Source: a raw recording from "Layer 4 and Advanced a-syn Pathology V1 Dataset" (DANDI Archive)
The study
Alpha-synuclein preformed fibrils, which seed Lewy-like aggregates, were injected into mouse primary visual cortex (V1), and neuronal calcium was later imaged there in vivo. The Thy1-jRGECO1a mice cover the advanced stage, 11-13 months after injection. The files do not say whether a given mouse received fibrils or was a control.

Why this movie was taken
It is one of many runs collected to follow V1 activity; it was not picked for its content and may be uneventful. Live mouse 1166, 12 months after injection, two-photon, visual stimulation run (DG, read as drifting gratings); stimulus times are not stored. jRGECO1a, a red calcium indicator in excitatory neurons, brightens when they fire; it does not label aggregates. Left: fluorescence, fixed contrast. Right: same field, dF/F against each pixel's 30th percentile, black 0% to white +62%; fine speckle is noise, embossed edges are tissue motion. Excerpt of raw frames 516-1115 of 1500 (10 Hz), 4 averaged per frame: 150 frames, 0.4 s apart, 0-59.6 s. Frames were rigidly aligned (up to 5 px) and smoothed in time and space, so brief or faint events may be blurred; bleaching is uncorrected. Scale not recorded; the view may be rotated or mirrored.

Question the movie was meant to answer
Do neurons in this V1 field change their calcium signal during the run, and if so where and when?

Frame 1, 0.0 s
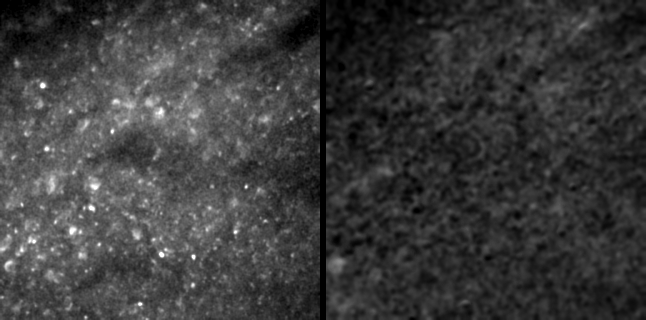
This field holds excitatory neurons of mouse primary visual cortex, their somata set in a dense neuropil of dendrites and axons that also carries jRGECO1a. When such a neuron fires, calcium enters through voltage-gated channels, binds the indicator and raises its fluorescence, which then decays over hundreds of milliseconds, so spike bursts appear as slower transients. In healthy V1, thalamic and recurrent cortical input drives many of these cells selectively for grating orientation and direction. The run asks whether and when that activity appears here, in a mouse 12 months after the injection date; whether it received fibrils is unknown, and aggregates would not show.

The network carries modest, diffuse activity rather than silence: the field averages about 10% above its 30th-percentile reference, with no sharp regional pattern. A ring-shaped soma at the edge of the field, in the cell-rich part, stands well above its surroundings; its nucleus looks dim because the indicator is largely cytoplasmic, and it is probably firing or recovering from firing. The compact, very bright spots show no matching rise and are probably indicator accumulated in lysosomes, as reported for jRGECO1a in V1 [PMC4846379], or age-related lipofuscin. The dark bands are probably blood vessels or their shadows.

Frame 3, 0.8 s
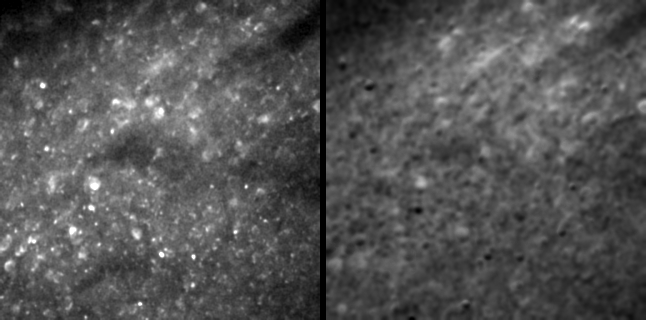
The V1 network moves from modest activity into a shared rise in calcium, which is slight at 0.4 s and clear by 0.8 s, when mean dF/F has almost doubled to about 19%. The jRGECO1a signal climbs across the neuropil, most strongly in the region beside the diagonal dark band, while the field's opposite end rises less. This broad increase probably sums calcium in many dendrites and axons driven together. A grating onset could do this, as could arousal or locomotion; without stimulus times they cannot be separated.

Individual neurons stand out too: a bright soma below the central dark patch gains signal, as does a ring-shaped one at the field edge nearest the stronger neuropil response. The elongated streaks may be active processes, though slight tissue movement could contribute. The compact bright spots now appear as dark points in dF/F, failing to follow their surroundings, which supports calcium-insensitive deposits. The soma active at 0.0 s does not rise further as its surroundings catch up, so it was probably recovering from earlier firing.

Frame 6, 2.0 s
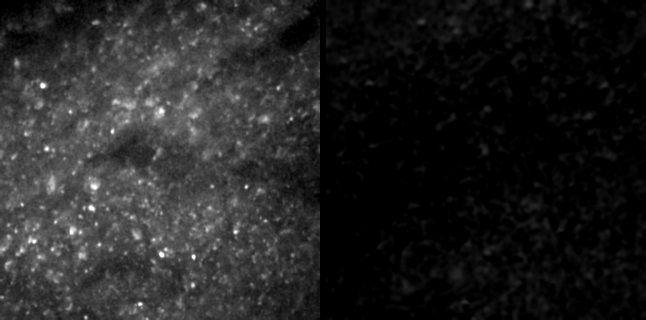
The V1 network finishes a brief shared burst and then falls quiet. Neuropil calcium climbs to a peak near 1.2 s, still strongest beside the diagonal dark band, drops steeply by 1.6 s, and by 2.0 s most of the field lies at or below its 30th-percentile reference. Once firing stops, calcium is pumped and buffered away and jRGECO1a releases it, so a fall within about 0.8 s fits synchronous input ending rather than a sustained response; in V1 the indicator's signal halves in about 0.4 s after a grating ends [PMC4846379].

The bright soma below the central dark patch peaks and fades with the neuropil. A cell at the patch's edge and another above it stand out longer, leaving faint signal at 2.0 s, probably because they fired later or more.

The quiet that follows could be reduced drive, inhibition, or a down state after a spontaneous up state. The compact calcium-insensitive spots keep their brightness through it, so loss of focus does not explain the drop. A grating response remains possible. The far end of the field, which rose less, now stays marginally above the rest.

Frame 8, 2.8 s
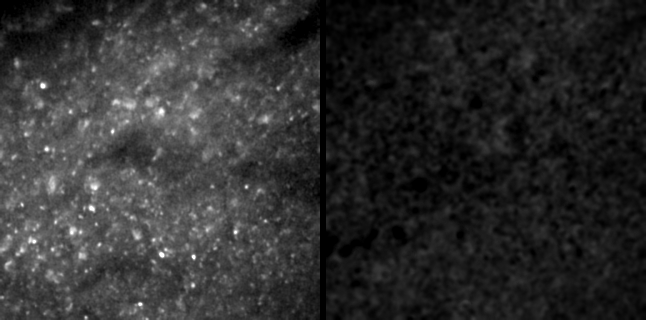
The V1 network comes out of its brief quiet, but only into weak, diffuse activity. Neuropil jRGECO1a signal returns across most of the field by 2.4 s and averages about 5% by 2.8 s, a quarter of the earlier burst's peak. The dip was therefore short, which fits a pause after synchronous firing followed by resumed background input. The calcium-insensitive spots stay constant meanwhile, so neither the dip nor the rebound needs a change of focus.

No soma clearly fires. The faint rise beside the central dark patch, present at 2.4 and 2.8 s, has no cell outline, so it is probably local dendrites and axons, or out-of-focus cells.

The bright soma below that patch, active in the burst, is now darker in dF/F than its surroundings, as is a chain of bright structures in the cell-rich part. These cells are probably silent, or less active than at other times in the run, while the neuropil around them recovers.

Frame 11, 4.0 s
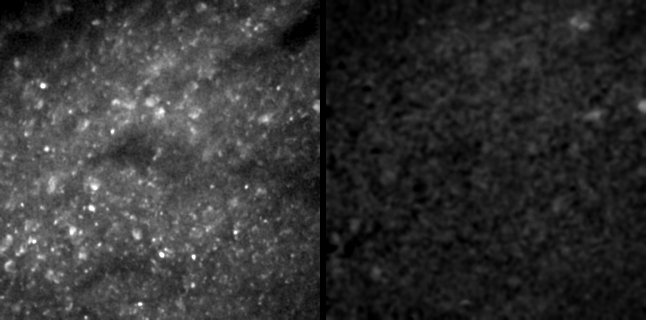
The V1 network shifts from shared activity to sparse firing in a few cells. The weak neuropil signal sags again at 3.2 s, recovers modestly by 3.6 s and then holds or eases slightly, staying well below the earlier burst. Against this background, a compact soma at the field edge, on the side of the diagonal dark band, gains jRGECO1a signal, barely at 3.6 s and clearly by 4.0 s, when it reaches about 30%. A smaller, elongated source beside it and a cluster next to the band also rise from 3.6 s, and the cluster persists. A cell in the cell-rich part peaks at 3.6 s and is already fading at 4.0 s, so these neurons do not fire together.

Their local rises, without a matching neuropil surge, suggest a few neurons receiving selective or recurrent drive. They may be tuned to the current grating, but spontaneous firing would look the same.

The soma below the central dark patch remains at or near its resting level, so it is probably quiet. Paired bright and dark edges in the cell-rich part instead suggest slight tissue movement.

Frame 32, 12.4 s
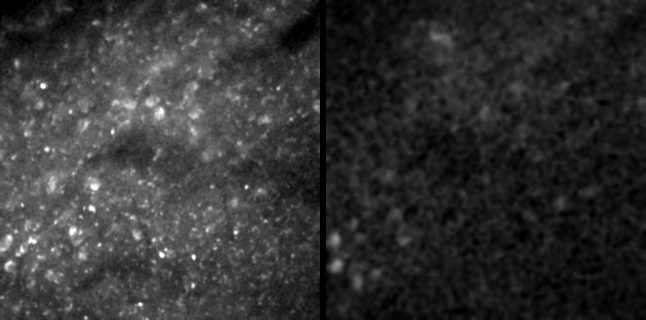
The V1 network returns to shared bursting, and each burst recruits a partly different set of neurons. Neuropil calcium surges first at 4.8-5.6 s, averaging about 21%, with the elongated process, a soma above the central patch and a pair near the field edge outlasting it. After a quiet spell it surges again by 8.8 s, strongest beside the diagonal dark band both times, then collapses below reference nearly everywhere by 10.0 s. A weaker rise follows only 2 s after the second burst, at 10.8-11.2 s, and falls away by 12.0 s; modest signal returns at 12.4 s. Alternating synchronous drive and pauses would produce this, whether from successive gratings, arousal or spontaneous up and down states.

A small soma between the central patch and the band leads the 8.8 s burst, while several other somata above the patch stand out in the weaker one. The process brightens and fades with the bursts, favouring calcium in a dendrite over movement.

Somata at the edge of the cell-rich part behave differently: one stays near 35% through the 10.0 s trough, and neighbours join it by 10.8-11.2 s, some remaining up at 11.6-12.0 s. They probably receive sustained local or tuned drive. The edge soma active at 4.0 s is now nearly quiet.

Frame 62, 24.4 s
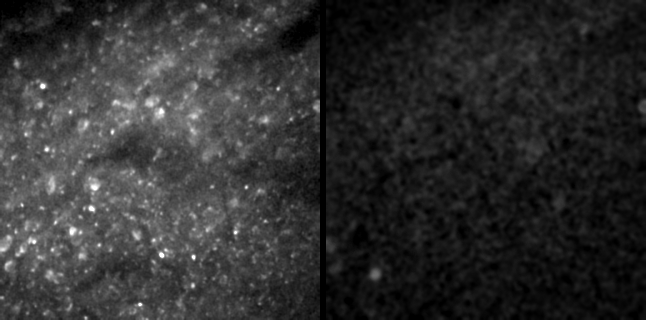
The V1 network runs through three more shared bursts and is again in weak recovery, with firing concentrated in a few cells. Neuropil calcium peaks at 12.8-13.2 s, climbs more slowly from 16.0 s to a peak at 17.2 s, when a row of somata above the central patch fires strongly, and peaks again at 20.4-20.8 s. The last burst is strong near the diagonal dark band and recruits somata around the patch and a tight group at the edge of the cell-rich part. A neighbouring soma beside the patch brightens more by 20.8 s, so the cells do not all peak together.

Calcium then collapses, falling below reference almost everywhere by 22.0 s, while calcium-insensitive spots keep their brightness. That supports withdrawn drive or inhibition rather than a focus change. One cell-rich soma stays bright through it, so its calcium outlasts the network's.

Recovery is staggered: somata above the patch brighten at 22.8 s and persist as neuropil sags at 23.2 s, then lose their signal by 24.0 s. Another cell-rich soma, which also fired alone near 14.8 s, is faint at 23.2 s, peaks around 24.0 s and is already fading, consistent with a brief spike burst largely independent of the neuropil.

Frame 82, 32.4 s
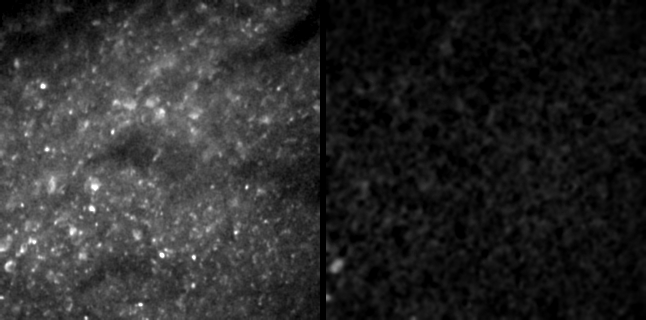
The V1 network fires three shared bursts in close succession, then enters a deep pause. A burst at 24.8-25.2 s is followed only 2 s later by the strongest of the three, at 26.4-27.6 s, when rows of somata above the central patch and a ring of cell-rich somata light up. A small soma between the patch and the diagonal dark band is up first, at 26.0 s. The tissue moves during this burst: even calcium-insensitive spots lose about a tenth of their contrast by 27.6 s. The animal may therefore have moved or been aroused, and some cell changes are uncertain.

By 28.4 s many somata still carry calcium from that burst, but one deep in the cell-rich part rises anew before neuropil and the elongated process peak at 28.8 s. A soma above the patch and the bright one below it outlast the neuropil at 29.6-30.0 s. The upper cell's neighbour fired at 25.2 s; its later darkness coincides with the movement, so silence cannot be inferred.

By 30.4 s almost the whole field is below reference. The spots have recovered by then, so withdrawn drive or inhibition fits better than lost focus. Neuropil begins returning at the field's far end, while the ring-shaped edge soma, faint near 31 s, brightens by 32.4 s, probably firing independently of any shared burst.

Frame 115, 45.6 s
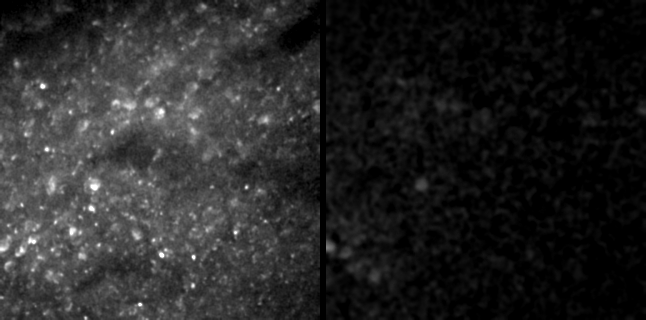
The V1 network fires shared bursts at 33.2-33.6, 36.8 and 40.4 s, falls into its deepest trough so far, then recovers through a few cells before bursting again. The soma below the central patch joins the first two and stays up into the pause near 38-39 s, whereas the third is led by neuropil toward the diagonal dark band. Slight tissue displacement accompanies the first, so its finest cell edges are less certain.

Only scattered somata exceed reference at 41.6 s, and by 42.0-42.4 s the whole field lies below it, about 16% under its average. Calcium-insensitive spots hold their brightness at that moment, which argues against a focus shift or absorption by blood; withdrawn drive or inhibition, on a slowly falling baseline, fits better.

Somata at the edge of the cell-rich part regain signal first, at 42.8-43.2 s, while neuropil stays low, so their firing probably does not need the shared burst. The soma below the patch follows at 43.6 s. Neuropil surges by 44.8 s, again strongest toward the band, together with cells above the patch, and has largely collapsed by 45.6 s. The soma below the patch and several edge cells outlast it, suggesting later or prolonged firing. The ring-shaped edge soma active at 32.4 s is now quiet, so the edge cells are not active as a fixed group.

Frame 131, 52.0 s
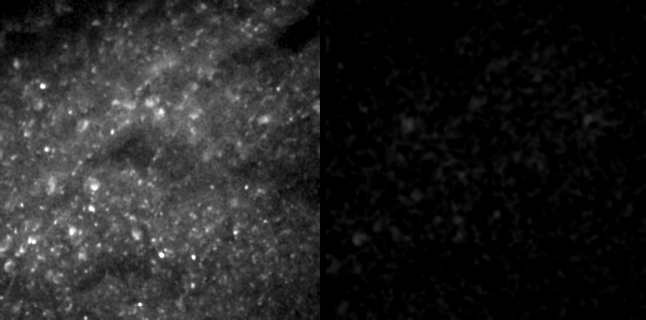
The V1 network completes another shared burst, pauses, and recovers weakly. A small source between the central patch and the diagonal dark band leads: its calcium is up by 48.0 s, before the neuropil surges at 48.4-48.8 s, strongest again toward the band. It is the same cell that led the 8.8 s burst, so its early firing recurs. Somata above the patch join at the peak, while the bright cell below it, active at 45.6 s, does not stand out.

Thirteen shared bursts since 1.2 s now fit a beat of about 4.0 s, with extra ones near 10.8 and 26.8 s. This favours regular drive, probably repeated gratings, over irregular arousal, although stimulus times are missing and an internal rhythm remains possible.

By 50.0 s the entire field is below reference. Calcium-insensitive spots keep their brightness, so lost drive or inhibition, on a baseline that has drifted down over the run, explains this better than a focus change. The leading source brightens at 50.8 s with only a weak neuropil rise near the band, and is fading by 51.2 s. By 52.0 s a soma beside the patch and one at the cell-rich edge are modestly active, again a changed set.

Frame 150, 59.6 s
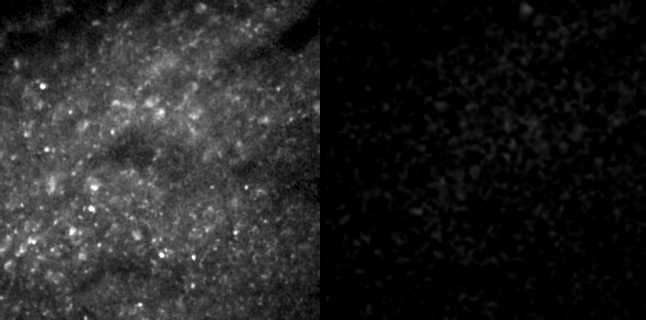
The V1 network repeats its cycle twice more: shared burst, near-complete silence, weak recovery. A burst at 52.8 s is strongest toward the diagonal band, with a pair of somata near the field edge; a few cell-rich somata hold calcium to 54.0 s as the rest falls silent. At 56.0 s activity is sparse, with a small source on the elongated process already up; it is not the cell that led at 48.0 s. By 56.8 s the neuropil surges, strongest toward the band, with somata above, beside and below the patch and a group at the cell-rich edge. The somata hold calcium as neuropil fades at 57.2 s; only a few, mainly edge cells, outlast it at 57.6 s, probably having fired longer or more strongly.

These bursts extend the roughly 4 s spacing, strengthening the case for periodic gratings without proving it. The whole field is below reference at 58.0-58.4 s, the deepest trough of the clip, yet calcium-insensitive spots barely dim. Real quiet on a slowly falling baseline, perhaps from bleaching, fits better than lost focus. Neuropil returns weakly toward the band by 59.6 s, and a soma at the nearby field edge, also active in the burst, stands out.

Neurons here clearly change their calcium, jointly and individually, but neither tuning nor an effect of synuclein can be judged.

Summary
Excitatory V1 neurons take up calcium when they fire, and jRGECO1a sums this over somata and the surrounding neuropil. The network alternated between shared bursts and short pauses: fifteen bursts from 1.2 to 56.8 s, spaced 3.97 s on average, with extra ones off the beat near 10.8 and 26.8 s. Most lasted about 1-2 s and were strongest toward the diagonal band. Regular drive, probably gratings, fits best: three other grating runs (one from this mouse) also show a component at about 4 s, clearest in two, while two spontaneous runs (one from this mouse) do not. In other mice, V1 neuropil responds to gratings more reliably than somata [PMC5519560]. Somata joined in changing combinations: some led, some outlasted the neuropil, and cells at the cell-rich edge stayed active through some pauses (10.0 s). Burst peaks fell through the run, but the rise from each trough did not clearly shrink; the baseline sank by about 11%. Troughs were not focus loss, because calcium-insensitive spots stayed within a few percent while the field dropped 12-17% below its mean. Tissue movement did accompany the 26.8 s burst.

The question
Yes, neurons change their calcium signal, and the movie answers where and when clearly at the level of the network but only partly for single cells. Neuropil surges at roughly 4 s intervals across the field, most strongly toward the diagonal band, between quieter periods such as 2.8 s. Individual changes are clear in edge somata at 10.0-12.4 s, in a cell-rich soma at 24.0 s, and in the soma below the central patch, with edge cells, at 45.6 s. At 59.6 s only weak neuropil signal and one edge soma remain. Small cells, onset order and slow baseline changes are less certain because of averaging, movement (26-30 s) and possible bleaching. Without stimulus times a grating response is probable rather than shown, and tuning and any synuclein effect cannot be judged.

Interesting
1. Off-beat bursts near 10.8 and 26.8 s each followed a regular burst by 2 s. The second lit many somata and came with tissue movement, which makes arousal or locomotion likelier for it; stimulus-offset or spontaneous events remain possible for both. I am confident of the timing and movement, not the cause. Align them to stimulus, pupil and running records, and compare with grey-screen runs.

2. Edge cells of the cell-rich part sometimes kept high calcium after the network fell quiet (10.0, 45.6 s), with changing membership. This could reflect tuning, local recurrent drive or altered excitability. I am fairly sure of the persistence. Repeated orientations, neuropil-corrected traces and comparison of fibril and control mice would test it.

3. The baseline sank while burst size from trough to peak held. The four grating runs declined 11-20% and the two spontaneous runs hardly at all. Bleaching, which could differ with laser settings, or adaptation of tonic activity to the stimulus could do this; confidence in a biological cause is low. Bleach correction, a calcium-insensitive reference channel, laser-power records and inspection of the remaining raw frames would separate these.

